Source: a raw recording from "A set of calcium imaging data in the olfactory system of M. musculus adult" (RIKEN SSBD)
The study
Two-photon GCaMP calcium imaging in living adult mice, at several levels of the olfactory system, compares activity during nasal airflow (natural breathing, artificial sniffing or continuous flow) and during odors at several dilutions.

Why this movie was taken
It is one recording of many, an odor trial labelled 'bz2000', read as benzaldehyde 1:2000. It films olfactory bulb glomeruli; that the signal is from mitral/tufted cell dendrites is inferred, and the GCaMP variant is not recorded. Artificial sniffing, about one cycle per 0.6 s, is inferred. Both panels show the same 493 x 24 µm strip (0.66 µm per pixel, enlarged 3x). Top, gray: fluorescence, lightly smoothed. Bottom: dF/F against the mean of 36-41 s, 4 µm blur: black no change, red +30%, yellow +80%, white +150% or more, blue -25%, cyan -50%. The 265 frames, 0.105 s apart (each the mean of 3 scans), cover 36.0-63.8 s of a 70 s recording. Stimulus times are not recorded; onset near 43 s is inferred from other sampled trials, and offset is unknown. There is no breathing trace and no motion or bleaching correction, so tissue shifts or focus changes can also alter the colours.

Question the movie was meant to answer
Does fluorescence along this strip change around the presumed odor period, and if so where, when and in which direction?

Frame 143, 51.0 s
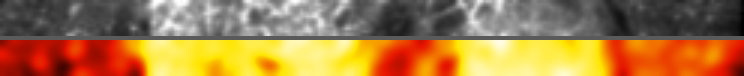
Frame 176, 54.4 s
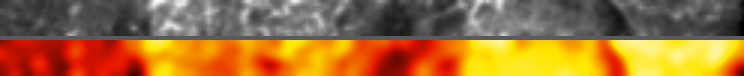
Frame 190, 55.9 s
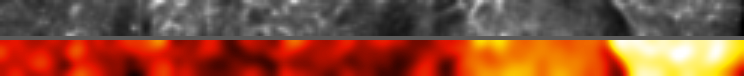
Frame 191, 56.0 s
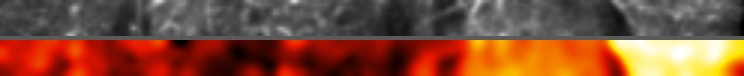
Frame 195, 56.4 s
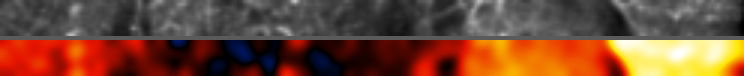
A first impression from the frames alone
A nearly silent glomerular territory builds up over seconds during the odor trial and stays active long after its neighbours fall. Frames: this tissue is flat before the stimulus and only about +20 to +25% by 44.6 s. It then climbs from about 48 s to about +75% at 52 s and +120% at 55.9 s, and still holds about +95 to +110% at 63.8 s, some 8 s after the brightest neuropil collapsed. Fine processes become visible inside it. Per the earlier notes, increased airflow alone leaves it almost unchanged. Knowledge: odor input to a glomerulus can grow over repeated inhalations, and mitral/tufted dendrites can support recurrent excitation. Inference: cumulative low-affinity input, slow disinhibition or self-sustained dendritic excitation are all possible. The main rival is a lasting axial shift that brings a brighter layer into focus; the newly resolved processes and the dim baseline make this serious.

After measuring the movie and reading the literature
Quiet smell glomerulus ramps up slowly, stays lit
In one odor trial of one mouse, a nearly silent patch of olfactory bulb brightened over about 7 s, pulsing opposite to its two bright neighbours in 18 of 18 sniff cycles, and stayed bright for at least 8 s after they began to fall.

First, what could not be tested. There is one odor trial, no blank, no z-stack or red reference, and no stimulus or breathing trace. Slow axial motion and mechanism therefore stay open.

During this benzaldehyde trial two large neuropil territories of the mouse olfactory bulb light up at about 43.6 s, pulse with each artificial sniff and drop from about 55.4 s, taken as odor offset. Beyond an oblique dark line, a dim third territory gained only about +20% in the first 4 s, then climbed from 48 s to +78% at 52 s and about +120% at 56 s. It was still +104% at 63 s, near the end of the excerpt. The ramp is also in raw gray; percentages depend on an unsubtracted offset.

The informative point is rhythm. This territory pulses half a cycle away from its neighbours: 18 of 18 cycles during odor were opposite, against 0 of 18 for two other regions. The pulse grew about fourfold while its neighbour's did not, and phase jumps across the dark line. Scattered light would have the same sign, and fixed detector coupling would have darkened the territory at onset, when it brightened. Against odor specificity, a much weaker opposite rhythm occurs in the airflow movie, 16 of 18 cycles during airflow and 10 of 10 after, so slight cross-talk in the rhythm is possible.

Focus was the main worry. Tissue drifts up to about 1.8 um, from before the odor, and the drift near this territory roughly parallels the ramp. Yet in-plane shifts change brightness by at most 4%, and drift halves by the end while brightness holds. Peak and trough images have the same texture (0.99), and motion gradients explain 3% of their difference. Focus may add; it probably does not create the response.

In the airflow movie the slow rise is absent (at most about 15%, against 340% on the same gray scale).

I read it as slow recruitment of one late-phase glomerulus. Weak input may build over many sniffs, or inhibition from an adapting neighbour may lift. The trend correlation of -0.84 suits the latter, but cycle-mean changes went the other way (+0.52). Whether the tail is firing, leftover odor or slow calcium clearance is unknown.

Slow-rising mitral cells during 15-s odors are in PMC4219419; facilitating and prolonged glomerular glutamate signals are in PMC8059884. What is left as new is one example of a growing antiphase ramp beside adapting neighbours, not found in the passages read. The probable source paper (Iwata 2017, inferred) could not be opened and may plot this trial.

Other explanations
1. Axial or tissue shift: about 10% for most of the effect; a minor contribution is likely. For: 1-3 px (0.7-1.8 um) drift in y in every region, starting about 39 s, before odor; R's drift (1.0 px at 46 s, 2.2 px at 52-59 s) parallels the rise; x displacement of about 1.5 px in the dark-line/R window, perhaps brightness-driven; registration score down to 0.84-0.90; R's high-pass texture match to its baseline 0.83-0.90 after alignment, to the airflow movie only 0.4-0.55 late. Against: in-plane shifts change R by -4 to +2.5%; drift halves by 63 s while R is still +104%; the score drops mainly at 44 s, before the ramp; no sniff-locked displacement accounts for the pulses; R's high-pass texture at 44-51 s already matches that at 52-55 s (0.88-0.90), so the fine pattern was there before most of the rise. Slow axial motion remains unmeasured.
2. Scatter from G1/G2: <3% for the main effect (opposite pulse sign; R rises as G1 falls). It may add to the first +0.2.
3. Detector coupling to bright neighbours: <3% for the ramp. A fixed negative coupling predicts a fall at onset, yet R rose 16 -> 27 units; slopes differ, -0.002 to -0.003 in odor and -0.0003 to -0.001 during airflow. For a small contribution to the rhythm: weak antiphase also occurs with airflow (16 of 18 cycles), and after airflow the slope is -0.0023.
4. Glial or blood signal: <5%; hard to reconcile with 1.67 Hz pulses that grow with the signal.
5. The reader's self-sustained dendritic excitation: about 15% as cause of the tail; untested.

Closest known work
Nearest by time scale: PMC4219419 (opened, passages read): 15-s odors in mouse; mitral cells and glomerular interneurons show heterogeneous dynamics including slow rise, persistent increase and rare off-responses; tufted cells adapt quickly. Same slow build-up; differs in being single cells.

Nearest at glomerular level: PMC8059884 (opened, passages read): slow facilitating glutamate rises, prolonged increases returning slowly after offset, and slowly increasing responses recruited in weakly responsive glomeruli at higher concentration; MT-cell calcium follows glutamate. Shorter odors (2-4 s).

Left as new after these: one example of a ramp whose sniff pulses grow opposite in phase to adapting neighbours; not found in the passages read.

Others opened, passages only: PMC6597857, varied inhalation-linked latency, mitral excitation outlasting sensory input. PMC3578271, juxtaglomerular OFF cells start at offset, unlike R. PMC11908152, stronger excitation goes with suppression of other glomeruli. PMC3610170, respiration-linked glomerular signals and apparent offset responses.

Not opened: Patterson 2013 (odor afterimage) and Matsumoto 2009 (odor-induced persistent mitral discharge), relevant by title or citation only.

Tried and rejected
In-plane motion as cause: at most 4%; motion gradients explain 3% of the sniff-locked image. Duplicate frames and saturation: negligible. Scatter and fixed detector coupling: wrong sign or not constant. Wholly new texture from another plane: not supported, but slow axial motion is not excluded. G1-R push-pull: not shown (+0.52). My earlier wording that the pulse appears only in odor and that antiphase is lost at offset is withdrawn: weak antiphase is present in the airflow movie, and G2 is a poor reference after odor offset. 

Processing: averaging 3 scans per frame (0.105 s, about 6 frames per sniff) blunts pulse amplitude but cannot create a half-cycle difference between neighbouring regions or a 7-s ramp. The 36-41 s baseline only scales dF/F; the ramp is also in raw gray. The unsubtracted offset and the low baseline affect the percentage, not the time course. The excerpt ends at 63.8 s, so the final decay is unseen.

